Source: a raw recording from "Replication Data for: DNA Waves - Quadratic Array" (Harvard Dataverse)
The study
Cell-free polymer physics, with no cells or enzymes. Solutions of purified, stained DNA are driven by pressure through a microfluidic channel holding a square array of fixed micropillars and filmed. DNA length (1 to about 166 kbp), concentration, buffer and pressure vary between recordings.

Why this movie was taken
It is one condition of that collection, not chosen for what it shows, and may be uneventful. 5 kbp DNA, 422 ng/µL, 5x TE with beta-mercaptoethanol (inferred 3%), nominal 100 mbar; when pressure was switched on or off is unknown. Companion recordings use 10, 50, 200 and 500 mbar. Widefield fluorescence, 10x, single panel, mid-array (inferred). Grey is DNA-bound dye (YOYO-1 per the paper); brightness roughly follows local DNA amount and illumination. Pillars (pitch about 18 µm) and walls are dark. About 1.60 µm/pixel (inferred), field about 819 µm. 225 frames, 42.1 ms apart, 25.26 to 34.69 s of a 60 s recording; exposure 19 ms, pairs of raw frames averaged. Contrast is fixed within this movie (gamma 0.8) and not comparable with others. Single molecules are not resolved, flow direction is not recorded, and fluid can pass several pillars between frames.

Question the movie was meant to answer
Under this condition, how is DNA fluorescence distributed across the array, and does it change over space or time?

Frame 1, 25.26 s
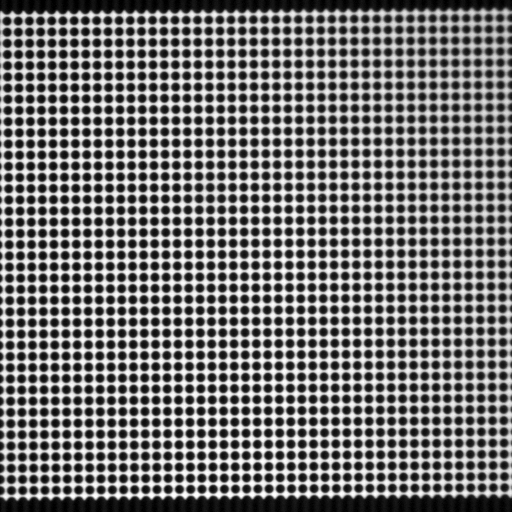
This is a cell-free polymer fluid: purified 5 kbp DNA, stained with an intercalating dye and pushed by pressure between fixed pillars. Each molecule is about 1.7 µm long when stretched and coils to a few tenths of a micrometre, far smaller than the 18 µm pitch. At 422 ng/µL the coils probably overlap, roughly threefold by my estimate, but such short chains should be at most weakly entangled. Flow between pillars alternately shears and stretches them. If they cannot relax between pillars, elastic stress builds up and can destabilise the flow. In other work, long, concentrated DNA in pillar arrays forms vortices and moving bands of higher and lower concentration. This recording tests whether short DNA at nominal 100 mbar does anything similar.

At this moment the DNA fills the pore space almost evenly from wall to wall, with every gap lit and no bands, streaks or depleted zones around the pillars. The brighter spots among each four pillars probably reflect the wider space there, blurred at 10x, rather than accumulated DNA. A gentle dimming and softening toward one end of the field looks like illumination or focus. One frame cannot show whether the fluid is moving, because a uniform solution looks the same flowing or still.

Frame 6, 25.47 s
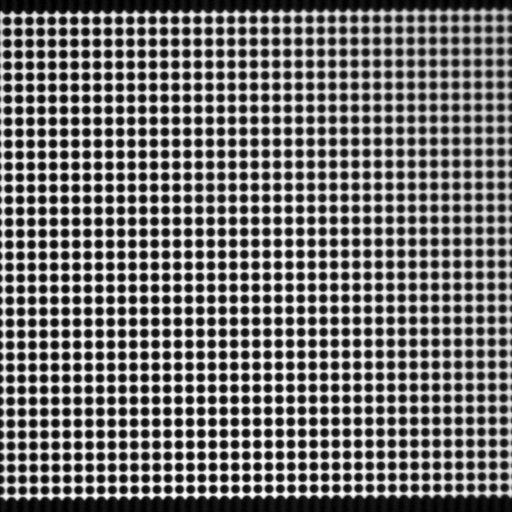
The DNA solution is flowing, from the softer, dimmer end of the field toward the sharper, brighter one, while staying evenly mixed. No band, streak or depleted wake forms in these 0.2 s, but a very faint texture in the DNA fluorescence, well under one percent of the signal, shifts downstream from frame to frame at roughly half a millimetre per second. The softer end itself stays put, as expected from illumination or focus. Because fluid carrying equally concentrated DNA enters each gap, the flow barely alters the fluorescence and is hard to see by eye.

Short chains offer a plausible reason for the calm. Scaling from relaxation times of longer DNA, a 5 kbp coil should recoil within milliseconds to perhaps a few tens of milliseconds, depending on the starting value. A chain takes some tens of milliseconds to travel one pitch, so it could lose much of its stretch before the next pillar and let little elastic stress accumulate. That cause is a guess; the flow is not.

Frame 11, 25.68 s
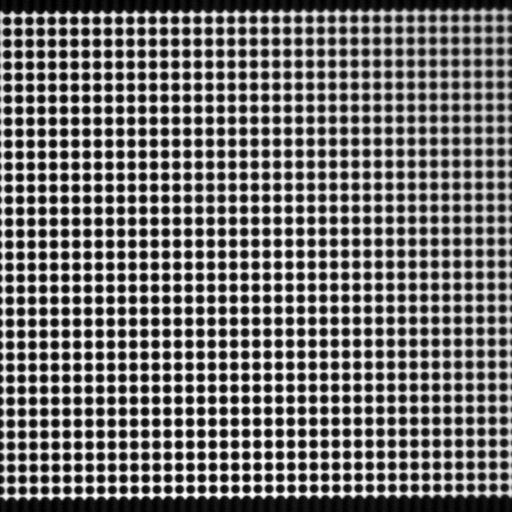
The DNA solution keeps flowing without any visible change in where the DNA is. Gaps between pillars stay equally filled and no denser or depleted region appears, drifts or fades, so the even distribution has now lasted about 0.4 s. The faint fluorescence texture still moves away from the softer end, at a typical 0.7 mm/s.

The pillar edges gain no bright rims or trailing strands, so DNA is not visibly sticking or piling up there, although a thin adsorbed layer would be lost in the blur at 10x. Steady brightness also gives no sign of bleaching. Flow helps explain that, because at this speed a molecule crosses the whole field in little more than a second and fresh DNA replaces it. The calm therefore belongs to moving fluid, which fits smooth flow of quickly relaxing short chains.

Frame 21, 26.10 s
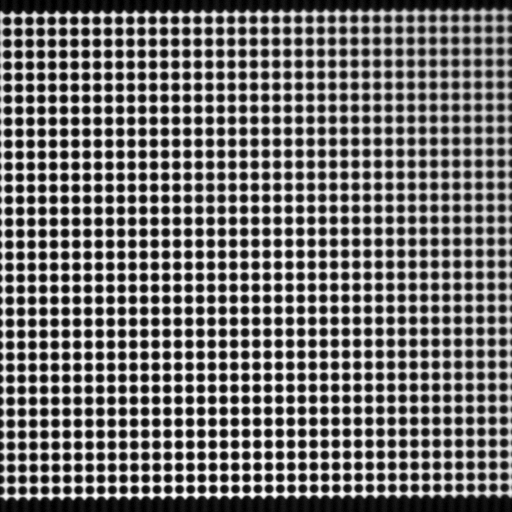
The flowing DNA solution stays uniformly mixed, now for about 0.8 s in total. Across this interval no gap between pillars gains or loses fluorescence beyond frame-to-frame flicker, and no band or depleted region appears or travels. The faint texture goes on drifting downstream at about 0.7 mm/s, so roughly a third of the field's DNA has been exchanged in this time.

Diffusion is unlikely to be what keeps it even. From published values for similar lengths, a 5 kbp coil in dilute solution diffuses at roughly 2 µm²/s. Overlap slows single coils, but concentration differences fade by collective diffusion, which osmotic pressure usually speeds up a few-fold. Even so, a band spanning several pillars would need tens of seconds to fade. Its absence suggests that no such bands are forming in, or being carried into, this stretch of the array. Fluctuations smaller than the gaps, or too faint for 10x, remain possible.

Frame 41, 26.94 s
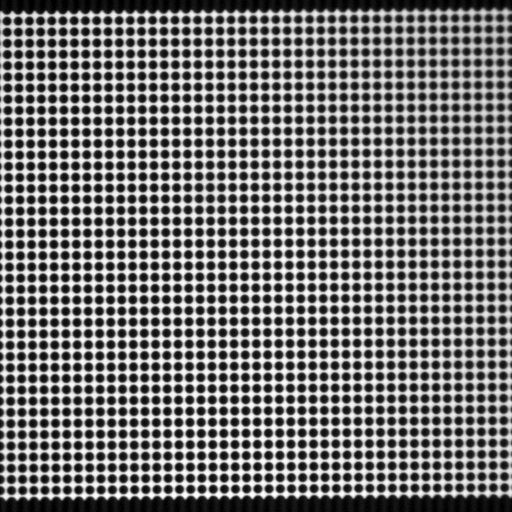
The DNA solution flows on evenly mixed, with no visible change over this 0.84 s or across the roughly 1.7 s watched so far. No gap brightens or dims beyond flicker, and no band forms, grows or passes through the array, while the faint texture keeps moving downstream at about 0.7 mm/s.

The row of gaps along each side wall also holds its brightness, with no depleted or enriched layer developing there. In other work, flowing polymers can migrate away from walls as shear stretches them. Here any such layer would probably be too thin to resolve, because the closely spaced pillars set the scale of the shear and the coils are only a few tenths of a micrometre across.

The DNA in view has by now been replaced about once since the first frame. The evenness therefore already applies to solution arriving from upstream, not only to the molecules first seen.

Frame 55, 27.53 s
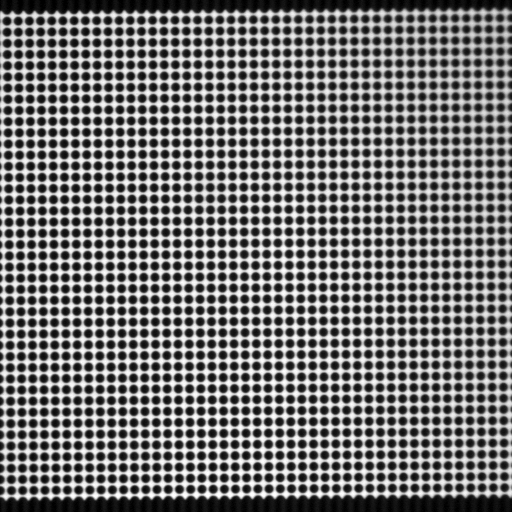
The DNA solution stays evenly mixed over these 0.6 s, about 2.3 s in all, as it flows past the pillars at a typical 0.6 mm/s. Every gap between pillars keeps its fluorescence to within flicker, and no band or depleted zone forms or passes.

No bright clump can be picked out in this interval either, so the DNA is not visibly aggregating. That fits the chemistry: the backbones are strongly negative, and 5x TE, with roughly tens of millimolar salt by my estimate, shortens their repulsion to a nanometre or two without removing it. Its EDTA also binds divalent metal ions that could help bridge chains. The coils can therefore overlap without sticking together, although aggregates too faint to rise above the noise at 10x would be missed.

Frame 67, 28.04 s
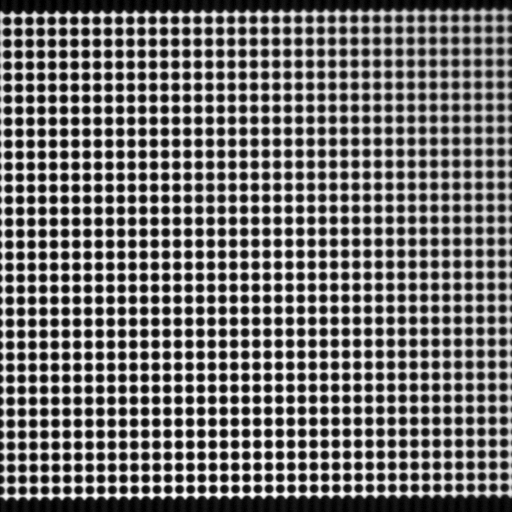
The flowing DNA solution stays evenly mixed over this half second, now about 2.8 s in all. No gap between pillars changes its fluorescence beyond flicker, and no band, clump or depleted zone forms or passes.

This steadiness describes where the DNA is, not what shape it has. The intercalated dye mainly reports how much DNA sits in each gap. Coils that stretch and recoil as they pass the pillars would give nearly the same brightness as relaxed ones, because the amount of DNA per gap is unchanged and single molecules are not resolved. The calm therefore argues against large-scale sorting of the DNA by concentration, but it does not show that the chains are unstretched or free of elastic stress. Seeing alignment would need polarised light. The flow, in contrast, does leave a trace, in the faint texture that drifts downstream at about 0.6 mm/s.

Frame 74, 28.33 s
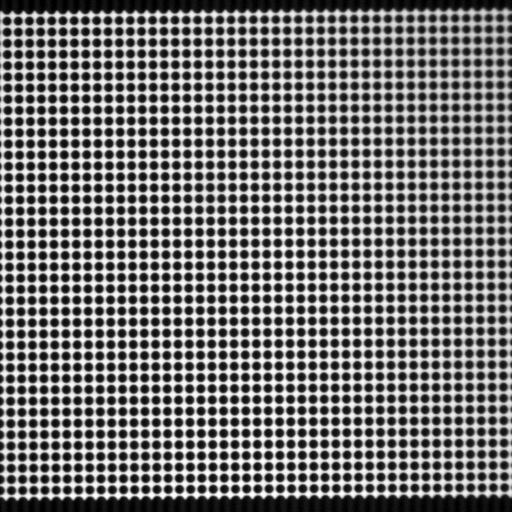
The flowing DNA solution shows no visible change over these 0.3 s, so the even distribution has now lasted about 3.1 s. Every gap between pillars keeps its fluorescence to within flicker, and no band or depleted zone forms or passes, including in the softer, dimmer area that varied most.

The stain has faded by only about 0.1 percent since the first frame. In other work, illuminated YOYO-1 generates reactive oxygen species that bleach the dye and can nick or break DNA, and beta-mercaptoethanol is added to limit this. Here flow alone could account for much of the stability: at about 0.65 mm/s each molecule spends little more than a second in view before fresh DNA replaces it. The reductant or weak light may contribute. The steady signal does not prove that the chains stay intact, because cutting a 5 kbp molecule in two would leave the stained DNA in each gap almost unchanged.

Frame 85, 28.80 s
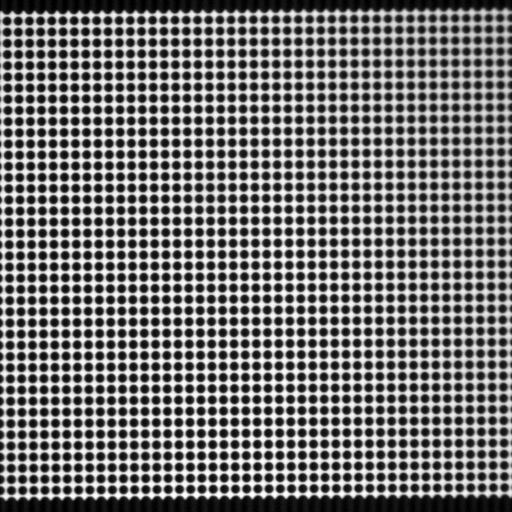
The DNA solution flows on evenly mixed over this half second, about 3.5 s in all. Every gap between pillars keeps its fluorescence to within flicker, and no band or depleted zone forms or passes, including toward the softer, dimmer end that varied most.

Inertia is unlikely to disturb this flow. At a typical 0.6 to 0.7 mm/s in channels about ten micrometres deep, the Reynolds number is below about 0.01, within the range of 9 × 10⁻⁵ to 6 × 10⁻² reported for related arrays [PMC10603618]. Any spontaneous unsteadiness would have to come from elastic stress in the stretched chains. The even fluorescence gives no sign of that, but cannot fully exclude it: vortices carrying equally concentrated DNA would stay invisible unless they also sorted the molecules by concentration. Smooth flow and weak unsteadiness without sorting both remain possible; fluid at rest does not.

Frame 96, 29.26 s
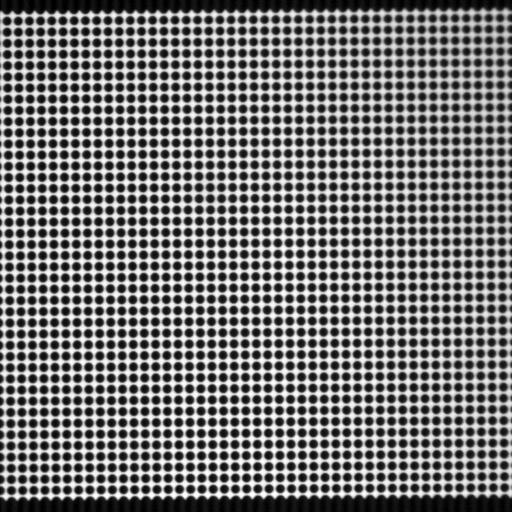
The flowing DNA solution stays evenly mixed over this half second, about 4.0 s in all. No gap between pillars changes its fluorescence beyond flicker, and no band or depleted zone forms or passes. The slight variation is now greatest in the brighter part of the array rather than toward the dimmer end, which fits wandering flicker better than a site where DNA keeps being sorted.

Osmotic resistance probably helps hold the mixture even. Where coils overlap, crowding a region further costs osmotic pressure, so any bunching driven by elastic stress has to work against it. At these speeds, a band forming upstream would be swept through the field in little more than a second, long before diffusion could erase it. None does, so the solution arriving from upstream is not being sorted into visible bands either.

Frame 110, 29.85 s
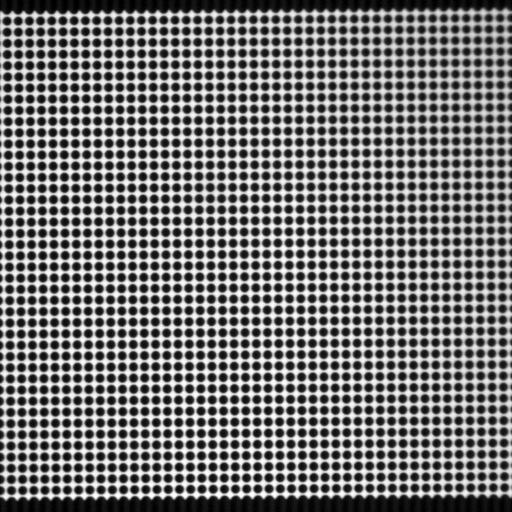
The flowing DNA solution stays evenly mixed over these 0.6 s, about 4.6 s in all. Every gap between pillars keeps its fluorescence to within flicker, and no band or depleted zone forms or passes. The slight variation is now greatest back toward the softer, dimmer end, so it still wanders rather than marking a place where DNA is being sorted.

Molecule numbers help explain the steadiness. At this concentration each cubic micrometre holds roughly 80 molecules, so the space around one pillar would contain about a hundred thousand if the channel is about 11 µm deep, as in closely related devices [PMC10893274]. Independent thermal wandering would then change that count by only a few tenths of a percent, too little to see by eye. The faint texture drifting downstream at about 0.7 mm/s could be small differences of this kind, although its source is not identified. A visible change would need many coils to be displaced together, and nothing of that kind appears.

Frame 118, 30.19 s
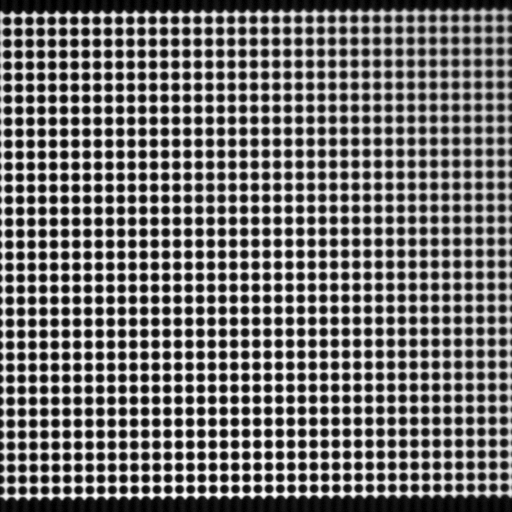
The DNA solution flows on evenly mixed over this third of a second, about 4.9 s in all, but one thing now stands out from it. From about 30.0 s a faint bright speck, a few percent above its surroundings, sits at the upstream edge of the field, in the narrow space between one pillar and the next along the flow. It holds there while the fluid streams past, so it is probably a DNA-rich clump or a stained contaminant caught in the slow fluid behind a pillar. In related square arrays, stagnation zones lie in just these places [PMC10893274].

No gap elsewhere gains or loses fluorescence beyond flicker, and no band or depleted zone forms or passes. At a typical 0.65 mm/s, the DNA in view has been replaced about four times since the first frame. The evenness therefore also describes solution arriving from upstream, which the pillars there have not sorted into bands.

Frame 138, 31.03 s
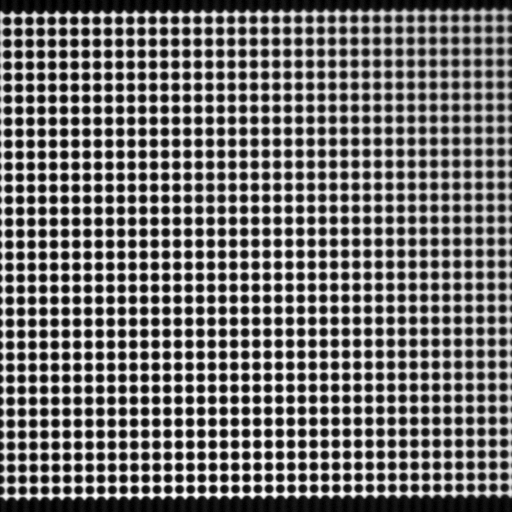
The bright speck works loose and travels downstream, while the DNA around it stays evenly mixed. It stays in its sheltered gap until about 30.6 s, then moves along the same pillar row at about 0.25 mm/s, less than half the typical 0.65 mm/s of the drifting texture. It probably stays in the slow fluid near the pillars, or near floor or roof. Every gap keeps its DNA fluorescence to within flicker, and no band or depleted zone passes.

Chain length may matter more here than DNA amount. Relaxation time rises steeply with length, so by my scaling a 5 kbp coil recoils a few hundred times faster than a 166 kbp one. At 0.65 mm/s a chain takes about 28 ms to travel one pitch. Dilute values suggest recoil in a few milliseconds. Scaling instead from the 1.43 s used for 48.5 kbp DNA in such arrays [PMC10893274] gives roughly 15 to 30 ms, so chains might keep some stretch. Either way, far less survives than in long DNA.

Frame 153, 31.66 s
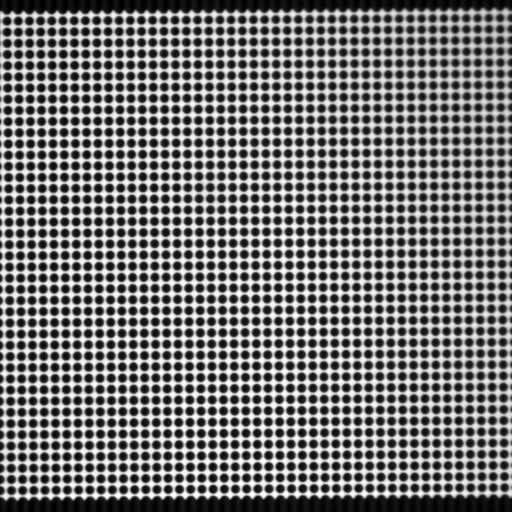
The bright speck moves on along its pillar row and is caught again, stopping at about 31.4 s in another space between successive pillars, nine pitches downstream of its first stop. Halting twice in the same kind of place points to the slow fluid or the pillar surfaces there. The DNA itself stays evenly mixed, about 6.4 s in all, with no band or depleted zone forming or passing as the solution flows by.

The chains need not be undisturbed. At the typical 0.6 to 0.7 mm/s, and with gaps about 4 µm wide in closely related devices [PMC10893274], shear there is probably several hundred per second. With recoil taking a few milliseconds or more, flow is then as strong as recoil or stronger, so coils are probably partly stretched and aligned in the gaps. Elastic instability in other curved polymer flows usually needs this stress to be strong and to persist along bending streamlines. The even fluorescence suggests that short chains do not reach that state here.

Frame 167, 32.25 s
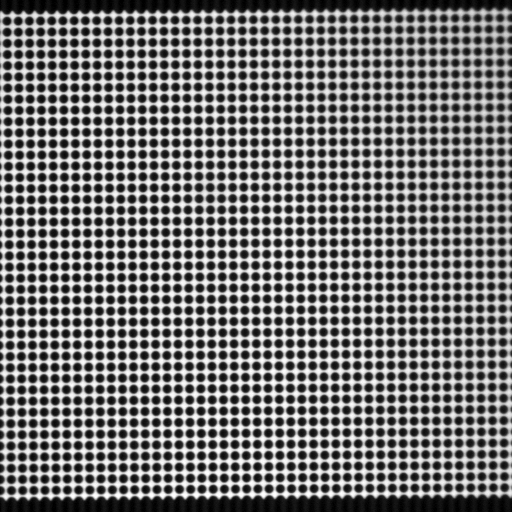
The DNA solution flows on evenly mixed over these 0.6 s, about 7.0 s in all, and the bright speck stays caught between its two pillars throughout. The faint texture meanwhile drifts past at about 0.65 mm/s, so the speck is held or sheltered and the surrounding fluid is not. Every gap keeps its DNA fluorescence to within flicker, and no band or depleted zone forms or passes.

The dye itself alters the chains little. YOYO-1 slides between base pairs and lengthens DNA by about 0.5 nm per dye, or about a third at saturation [PMC3799460]. The staining ratio is not given here; at the one dye per 50 base pairs of a closely related study [PMC10893274], a 5 kbp molecule would lengthen by only about 3 percent. Even full staining would take it from about 1.7 to 2.3 µm, still far shorter than one pitch. Staining is therefore unlikely to make these chains behave like much longer DNA.

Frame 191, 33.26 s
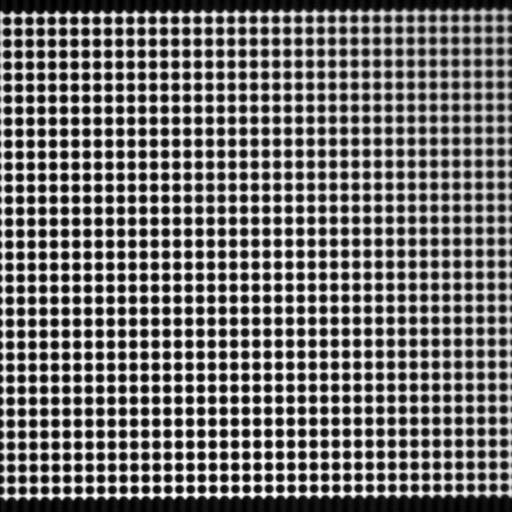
The bright speck escapes again, at about 32.6 s, and hops downstream from one sheltered gap to the next at about 0.25 mm/s, covering some 140 µm by the end of this second. In the last frame a second faint speck enters from the upstream side, in the open lane between two pillar rows. The DNA solution stays evenly mixed around both, about 8.0 s in all, with no band or depleted zone.

Besides recoiling fast, short chains have little slack to pull out. A 5 kbp molecule is only about 17 stiff segments long, taking each as roughly 0.1 µm, so going from a relaxed end-to-end distance near 0.4 µm to full length is about a fourfold stretch. A 166 kbp chain could extend more than twentyfold. Even fully stretched, these chains would therefore thicken the fluid against extension far less than long DNA at the same mass concentration. That probably lowers the elastic stress available to destabilise this flow.

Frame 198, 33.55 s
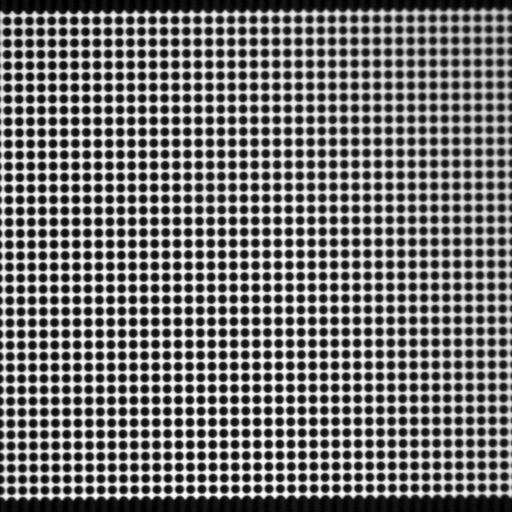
The DNA solution flows at very different speeds in different parts of the pore space. The second bright speck races down the open lane between two pillar rows at about 1.2 mm/s, crossing more than a quarter of the field in these 0.3 s. The first creeps along its pillar row at about 0.2 mm/s. The fast one probably rides near the middle of its lane, where fluid should move fastest, and the slow one in sheltered fluid or near a surface. The solution around them stays evenly mixed, and no band or depleted zone passes.

The flow also looks steady. The faint fluorescence texture moves at a similar typical speed, about 0.6 to 0.7 mm/s, here as earlier, so the driving pressure was probably on and nearly constant throughout. The even brightness alone would not have shown this, because starting, stopping or speeding up the flow leaves the amount of equally concentrated DNA in each gap the same.

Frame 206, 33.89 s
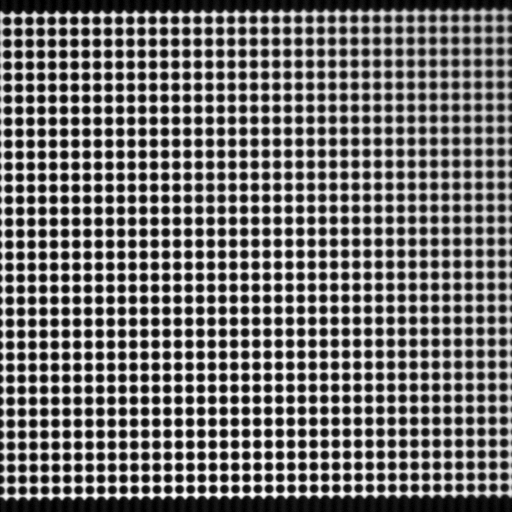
The fast bright speck leaves at the downstream edge at about 33.9 s, having crossed nearly the whole field in some 0.6 s at a steady 1.25 mm/s. It keeps to one lane between two pillar rows, without swerving or pausing, as smooth flow would carry it. The slow speck is caught a third time, at about 33.8 s, again between two pillars in line with the flow. The DNA stays evenly mixed around them, about 8.6 s in all.

At the fast speck's speed a chain would pass one pitch in about 14 ms, close to the time a coil may need to recoil. Speed rises with pressure in the companion recordings, so more stretch should survive at 500 mbar. Yet no moving band appears there either, only faint fixed streaks along the flow. That suggests that these short chains store too little stress to form travelling bands, or are not sorted by it, even when they have less time to recoil.

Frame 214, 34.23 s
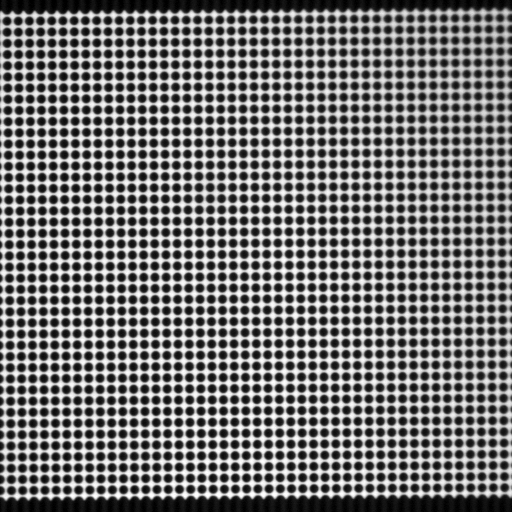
The DNA solution flows on evenly mixed over this third of a second, about 9.0 s in all, while the slow bright speck stays caught in its third gap between successive pillars. Every other gap keeps its fluorescence to within flicker, and no band or depleted zone forms or passes.

An even mixture is also what this solution should favour at equilibrium. Although the coils overlap, the DNA itself takes up only a few hundredths of a percent of the volume by my estimate. In other work, DNA forms separate ordered, liquid-crystalline phases only at tens of times this concentration or more. With no crowding or bridging agent listed, the chains have little reason to separate by themselves, so any bands would have to be created and maintained by flow. The fluid is flowing, at a typical 0.6 mm/s here, and still none appears.

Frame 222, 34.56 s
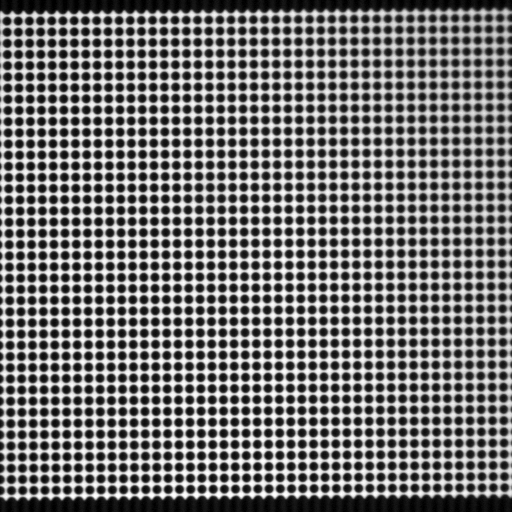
The flowing DNA solution ends this third of a second as evenly mixed as it began, about 9.3 s after the first frame. The slow bright speck breaks free at about 34.4 s and moves on downstream at about 0.25 mm/s. Elsewhere every gap keeps its fluorescence to within flicker, and no band or depleted zone forms or passes.

For this condition, the answer so far is that stained 5 kbp DNA fills the array from wall to wall and is carried through it without any resolved change in distribution, apart from a fixed gradient that is probably optical and a few stray specks. The likeliest explanation remains that short chains recoil quickly and have little slack, so they store too little elastic stress to sort themselves into bands. The watch covers only part of a 60 s recording and one stretch of the array, so slower or more distant changes are not excluded.

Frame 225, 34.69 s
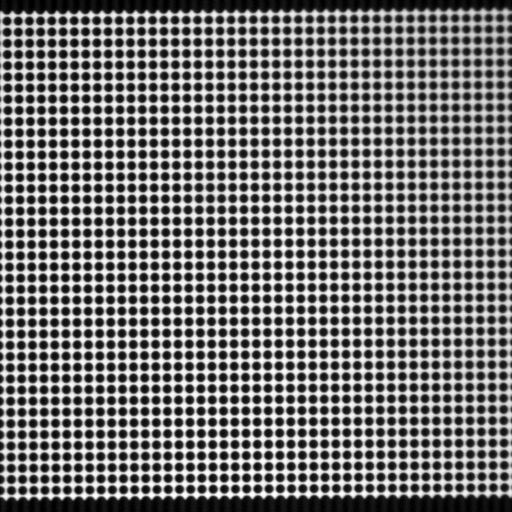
The DNA solution stays evenly mixed as it flows through this last 0.13 s, completing about 9.4 s without a visible change in its distribution. The slow bright speck moves about one pitch farther downstream and is then lost in the noise. A faint dull patch in the brighter part of the array keeps its place among the pillars. Its gaps look slightly dimmer and its pillars slightly lighter, which fits local blur better than missing DNA, since depletion would not lighten the pillars. It also stays put as fluid streams through it.

The result is a lack of resolved sorting in a solution that is moving. The drifting texture and the two specks show flow from the softer end toward the sharper one, typically 0.6 to 0.7 mm/s and up to about 1.25 mm/s. Short chains that recoil quickly and stretch little remain a plausible reason for the evenness, although the chains' shape is not seen.

